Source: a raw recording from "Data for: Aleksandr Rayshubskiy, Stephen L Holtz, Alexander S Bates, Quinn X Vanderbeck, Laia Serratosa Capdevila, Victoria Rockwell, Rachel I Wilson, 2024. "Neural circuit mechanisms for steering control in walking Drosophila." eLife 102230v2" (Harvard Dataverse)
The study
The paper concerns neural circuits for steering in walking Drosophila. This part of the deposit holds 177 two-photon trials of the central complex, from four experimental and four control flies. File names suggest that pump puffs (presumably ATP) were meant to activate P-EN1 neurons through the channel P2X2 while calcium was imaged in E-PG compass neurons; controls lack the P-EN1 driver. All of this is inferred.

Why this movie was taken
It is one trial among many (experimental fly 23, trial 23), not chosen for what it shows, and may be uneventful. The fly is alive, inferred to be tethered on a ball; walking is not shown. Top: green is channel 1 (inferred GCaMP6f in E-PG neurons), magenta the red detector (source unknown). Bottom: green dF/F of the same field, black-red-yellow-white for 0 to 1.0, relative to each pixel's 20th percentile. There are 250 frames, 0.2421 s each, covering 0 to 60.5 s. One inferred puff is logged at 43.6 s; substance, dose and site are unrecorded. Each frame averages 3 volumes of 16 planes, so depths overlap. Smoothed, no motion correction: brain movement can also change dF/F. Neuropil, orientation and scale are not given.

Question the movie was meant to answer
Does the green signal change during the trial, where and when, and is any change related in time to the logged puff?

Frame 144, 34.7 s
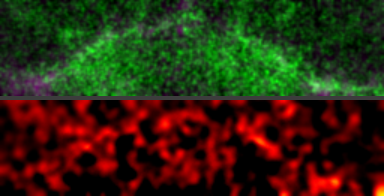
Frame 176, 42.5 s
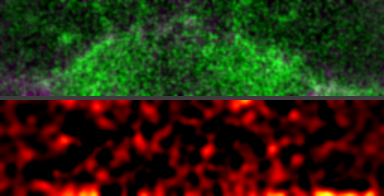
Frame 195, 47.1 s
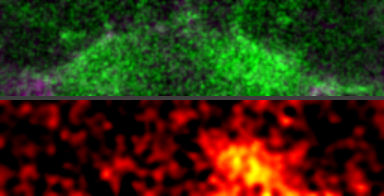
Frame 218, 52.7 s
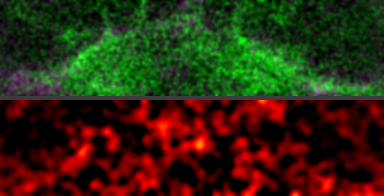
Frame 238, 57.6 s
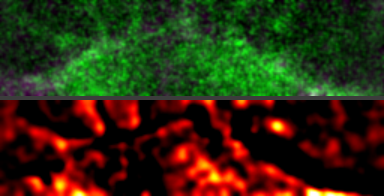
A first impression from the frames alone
Lower-midline E-PG signal switches on abruptly within half a second of the only logged puff, after about 17 quiet seconds. The notes record this region at rest at 43.7 s, about 0.7 dF/F at 44.0 s, about 0.9 at 44.5 s, and largely gone by 45.7 s. The 44.7 s frame shows a compact, nearly saturated patch there. No ridges trace the arch border at that time, so displacement explains it poorly. P-EN1 cells excite E-PG cells in known circuit models, so P2X2 drive would fit. The causal link is inference: there is one puff, activity also rose without a puff at 15.3 s, and the brain jerked at 43.5 s.

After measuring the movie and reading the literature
Compass signal appears just after one puff
In one recording, a patch of the fly's compass neurons at the cropped image edge lit up for about 1.5 seconds directly after the only logged puff; this fits the stimulus-evoked compass jump that the source paper already reports, but one puff cannot show that the puff caused it.

What is not tested comes first. Fly 23 has one puff here, walking is not available, planes cannot be registered separately, and the one driverless control movie opened is not clean. Cause is therefore inferred.

E-PG neurons hold the fly's heading as a local bump of activity in the ellipsoid body, and P-EN1 neurons shift it. In this trial a pulse, inferred to be an ATP puff, is logged at 43.6 s. A patch at the lower midline is at 0.04 in the frame containing the pulse, 0.98 in the next, 1.36 in the one after, and 0.17 by frame 189. It is the largest fast rise in the strip. The first reader's observation is right.

The brain jerks about 5 pixels at 43.3 s but has largely settled before the rise, and similar jerks elsewhere do not light the patch. The red channel shows no dye. The patch runs out of the bottom of the image, so the crop may make a bump that moved in look like one that switched on. Depth averaging leaves a small axial shift possible.

In three movies from two other experimental flies, 9 of 10 puffs are followed by an early rise at or above the 90th percentile of that movie, against 3 of 9 in the control (p=0.017). This depends on criterion and sector: at the 95th percentile it is 4 of 10 against 2 of 9 (p=0.37), and in one sector 7 of 10 against 2 of 9 (p=0.051). The control's own shift test is positive (p=0.012), and some rises in both groups began before the puff. Puffs were timed by hand, which could produce this.

The source paper supplies the stronger evidence. It describes ATP ejected into the protocerebral bridge of flies with P2X2 in P-EN1 cells, stimulus-locked rotation of the E-PG bump, jumps tending to one location, and few jumps in controls, in four flies each. By caption, Figure 4A-C and E plot this; the figures were not available. Turner-Evans and colleagues showed that P-EN activation evokes E-PG calcium ex vivo. The paper credits Green et al. 2019 with the jump (not opened).

I put a puff-evoked bump jump at about 75%, and a spontaneous move near a hand-timed puff at about 20%. The only unusual feature is the lack of a visible bump for 17 s beforehand. A bump below the crop explains that; a puff igniting a silent compass is not excluded but has little support. The event is real; its likely cause is the intended, published effect.

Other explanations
1. Spontaneous bump movement or turn near a hand-timed puff (about 20%). For: a jerk at 43.3 s, before the puff; left-side activity at 15.3 s with no puff; control rises near puffs, with shift p=0.012; no-puff trial active throughout. Hand timing could itself make shift tests positive. Against: onset in the first frame after the pulse, largest fast rise of the movie; chance of a single such onset in a -0.4 to +1.5 s window about 3%.

2. Brain displacement at the crop edge (about 3%). For: patch touches the crop; axial motion is not measurable. Against: displacement is near zero at peak, and displaced frames elsewhere lack the patch.

3. Dye bleed-through or pressure artefact (about 1%). Against: no red rise; local, lasting 1.5 s. Dye outside the imaged field would not be seen.

4. ATP or pressure acting without P-EN1 P2X2 (about 1%). Not excluded by the one control movie; the paper reports that jumps rarely follow ATP in controls.

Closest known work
Nearest, PMC12279373 (opened): same deposit, manipulation and ATP-evoked E-PG bump jump. Differs: here no bump is seen in the field for about 17 s before. Nothing established is left as new.

PMC5440168 (Turner-Evans 2017; passages opened): optogenetic P-EN activation evokes E-PG calcium (Figure 7C); differs in being ex vivo, imaged in the gall, with light.

Green et al. 2019: cited by the source for the same jump; not found in the searches, not opened.

PMC10881393 (passages opened): heading to steering; no P2X2 stimulation in passages returned.

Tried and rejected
In-plane displacement: registration (recovered a known 1.5/-2.0 px shift) leaves the patch unchanged. Red dye, repeated frames, saturation: absent. First registration attempt failed on a software argument. An onset detector with movie-specific thresholds gave 2/2, 3/4, 4/4 experimental and 5/9 control hits (p=0.136, 0.028, 0.023 and 0.097); it missed one visible rise (fly19 t27, 4.5 s), and counted control rises from before the puff. I replaced it with one uniform criterion. A search on bump amplitude in standing flies gave nothing relevant.

Projection: each frame averages 3 volumes of 16 planes, with smoothing and a crop. Averaging blurs onset to about 0.24 s and mixes depths; the 20th-percentile baseline scales dF/F but cannot set the timing; the crop hides where the bump was and may make a moving bump look as if it switched on. In-plane motion is rejected; an axial shift is not fully excluded.

